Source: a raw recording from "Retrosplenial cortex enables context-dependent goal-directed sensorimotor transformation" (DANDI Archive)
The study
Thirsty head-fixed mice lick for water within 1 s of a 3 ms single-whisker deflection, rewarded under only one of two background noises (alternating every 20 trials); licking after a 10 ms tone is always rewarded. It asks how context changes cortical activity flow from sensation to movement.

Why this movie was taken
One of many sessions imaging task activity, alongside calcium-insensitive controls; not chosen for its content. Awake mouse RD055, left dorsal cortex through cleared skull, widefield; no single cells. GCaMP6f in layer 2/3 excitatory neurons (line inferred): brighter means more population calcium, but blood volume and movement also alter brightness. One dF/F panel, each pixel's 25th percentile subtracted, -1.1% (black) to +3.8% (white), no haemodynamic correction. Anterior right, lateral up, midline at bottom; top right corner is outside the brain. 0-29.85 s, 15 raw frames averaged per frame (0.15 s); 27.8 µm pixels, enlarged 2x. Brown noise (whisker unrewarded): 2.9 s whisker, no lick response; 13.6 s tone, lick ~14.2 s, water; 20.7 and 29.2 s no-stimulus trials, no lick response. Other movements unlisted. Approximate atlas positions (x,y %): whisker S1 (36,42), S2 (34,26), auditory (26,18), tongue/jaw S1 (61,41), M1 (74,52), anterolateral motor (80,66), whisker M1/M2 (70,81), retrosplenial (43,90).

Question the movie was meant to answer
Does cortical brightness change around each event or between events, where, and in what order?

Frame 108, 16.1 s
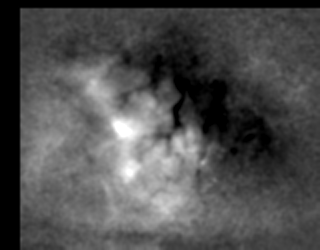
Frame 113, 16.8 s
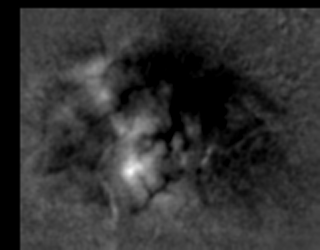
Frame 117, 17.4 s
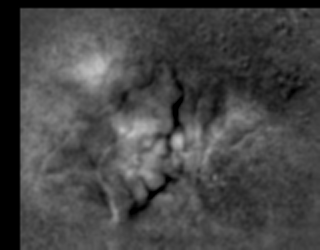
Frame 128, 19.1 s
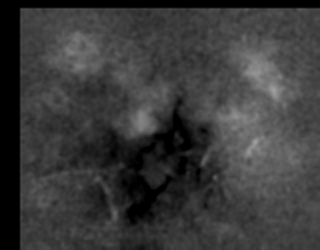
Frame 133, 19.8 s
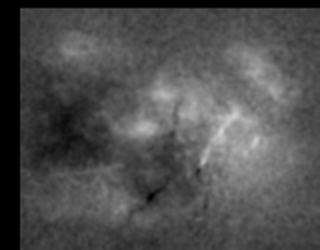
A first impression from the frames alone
Vessel darkening after the lick burst clears segment by segment, from lateral to medial. Seen: at 15.3-16.2 s the darkest segment lies laterally, beside tongue/jaw S1. By 17.4 s one nearly continuous line reaches toward the midline. By 18.8-19.1 s the lateral part is fading and the medial part is widest. By 19.8 s mainly a short segment near retrosplenial cortex remains. Known: active cortex dilates surface arteries, and middle and anterior cerebral artery branches can join across dorsal cortex. Inference: dilation, or its recovery, may pass along a connected arterial path over several seconds. Alternatively, each segment may follow later firing nearby, since medial S1 kept bursting until 18.8 s. A moving vascular response could look like cortical activity flow in uncorrected widefield data.

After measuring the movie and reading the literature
Vessels darken after licking; one-way clearing unproven
After a mouse licks, dark blood-vessel lines really do appear in its cortex image, but the impression that one of them clears from the side of the brain toward the middle disappears once the brightness of the neighbouring tissue is subtracted, although a delay of half a second or so could have been missed.

Tests this claim needs and how they stand. Raw-image vessel tracing, green reflectance and motion registration: cannot be run here. Tissue subtraction: run, order lost. Repetition: run, not found. Sensitivity of the subtraction: run, only partly passed.

When a mouse licks, orofacial cortex fires and surface arteries widen; more blood absorbs more light, so vessels look dark in uncorrected fluorescence. The first reader saw such a line after the lick at 14.2 s and thought it cleared from lateral to medial.

The line is real in this one event: 10-41 baseline SD, one central trough, and the same place within a pixel in another session. Dark vessels follow licking in 4 of 5 other movies, including one GFP mouse. That it is an artery dilating is inferred.

Raw brightness on the line clears laterally first (18.9 to ~19.95 s, rho 0.85), but with tissue subtracted rho is -0.14 to 0.07 at three thresholds. Could subtraction have hidden a real lag? In the event frames an injected 1.2 s lag was plain on one side (rho 0.98) and weak on the other (0.58, missed at 70 %); 0.6 s was missed on that side. So a large lag is unlikely, a sub-second one remains possible, and the tight 70 % recovery (18.3-18.9 s) proves little. Does tissue carry the order? Six off-vessel paths all lean the same way (rho 0.36-0.82), but only two reach p 0.05. The tissue account is therefore favoured, about 65 %, not proven.

It does not repeat: 0 of 3 same-vessel events in the same mouse and 0 of 9 other lick events (weak test) show significant lateral-first recovery. One of the three leans that way (rho 0.49, p 0.10), with raw brightness leaning opposite, which the tissue account does not explain.

Onset is different: medially 16.5-16.8 s against 15.3-15.45 s laterally, with the middle earliest at 14.85 s. Local firing fits better than a wave: a medial burst at 16.2 s, and good kernel fits in three of four quarters in the other session. The fixed kernel fails in the main movie, and over all vessel pixels onset has the opposite sign.

Processing matters. The movie is dF/F with a per-pixel percentile removed, 0.15 s averages, smoothing and a black floor; the floor clips the lateral end at 16-17 s. Without haemodynamic correction, line and tissue brightness mix, so the displayed order can arise from this picture.

The nearest work opened measures dilation spreading along pial arteries at ~4 mm/s (PMC12337775) and 1.15 mm/s (PMC7481125). The source passages read discuss no vessels. Nothing new is established; the lesson is to subtract tissue, and test that subtraction, before timing vessels.

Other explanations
(1) Dilation or recovery travelling lateral to medial along one artery: ~10 %. For: raw order; half-onset later medially (16.5-16.8 vs 15.3-15.45 s); hint in 1 of 3 same-vessel events. Against: no order after subtraction; middle first at both half-onset and half-recovery; contrast gap at ~1.2 mm; opposite sign in the other two same-vessel events.
(2) Separate vessel segments each following local firing: ~20 % for a small real recovery order, and the preferred reading of onset (~55 %). For: medial burst at 16.2 s; in the other session a fixed kernel gives r 0.93-0.96 in three of four quarters. Against: the same kernel gives r 0.24 in the fourth quarter and -0.12 to 0.47 in the main movie; per-quarter kernels fit (r 0.78-0.95) only with post hoc peaks of 1.75-2.75 s; the tissue signal is blood-contaminated.
(3) Movement producing the lines: ~5 %. Against: single trough, same place in two sessions, lasts seconds. For: embossed texture at ~17.4-18.3 s shows some movement; registration untested.
(4) Display clipping: distorts the lateral end and blunts the injected-lag control, but most of the raw order at 18.9-20 s lies above the floor.

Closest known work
Nearest: PMC12337775 (opened, passages): dilation spreads outward along pial arteries of awake mice at ~4 mm/s from focally activated cortex, set by endothelial gap junctions. Same: surface arteries, awake mice, timing along the vessel. Differs: haemoglobin imaging, controlled focal activation, averaged trials, onset velocity.
PMC7481125 (opened, passages): retrograde pial dilation at 1.15 mm/s (total haemoglobin ~1.6 mm/s), awake mice. Differs: stimulus-induced, OCT, peak timing.
PMC8270975 (opened, passages): dilation onsets vary between vascular arbors. Differs: two-photon, single whisker.
PMC12119086 (opened, passages): GFP shows blood-related signals in widefield and two-photon imaging, spatially uneven. Differs: visuomotor behaviour, no order along a vessel.
PMC7556878, PMC8285666: search abstracts only.
Left as new: nothing established; a recovery order along one vessel after licking was not found in print in these searches, but it is not shown here either.

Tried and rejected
Measurements against or weakening the reading are kept here too. Block test over ten lick events: onset often at the window edge and recovery near its end (main, other5, other6), so weak; onset signs are mixed (other2 3.2 s lateral-first, rho 0.62, p<0.001; main and other3 3.3 s medial-first, rho -0.24 and -0.31). Segment tracings: other3 quarters recover within ~0.3 s in two events; the GFP mouse runs medial 6.9 s to lateral 10.8 s, opposite to the claim but clipped and with shallow tails. Raw brightness in other5 at 23.2 s is lateral-first at 70 % (rho 0.82, p 0.001) but not at 50 % (rho 0.32). Injected-lag control in event frames passes clearly on one side only. Fixed kernel fails in the main movie. dF/F motion registration not attempted: raw frames are not supplied.

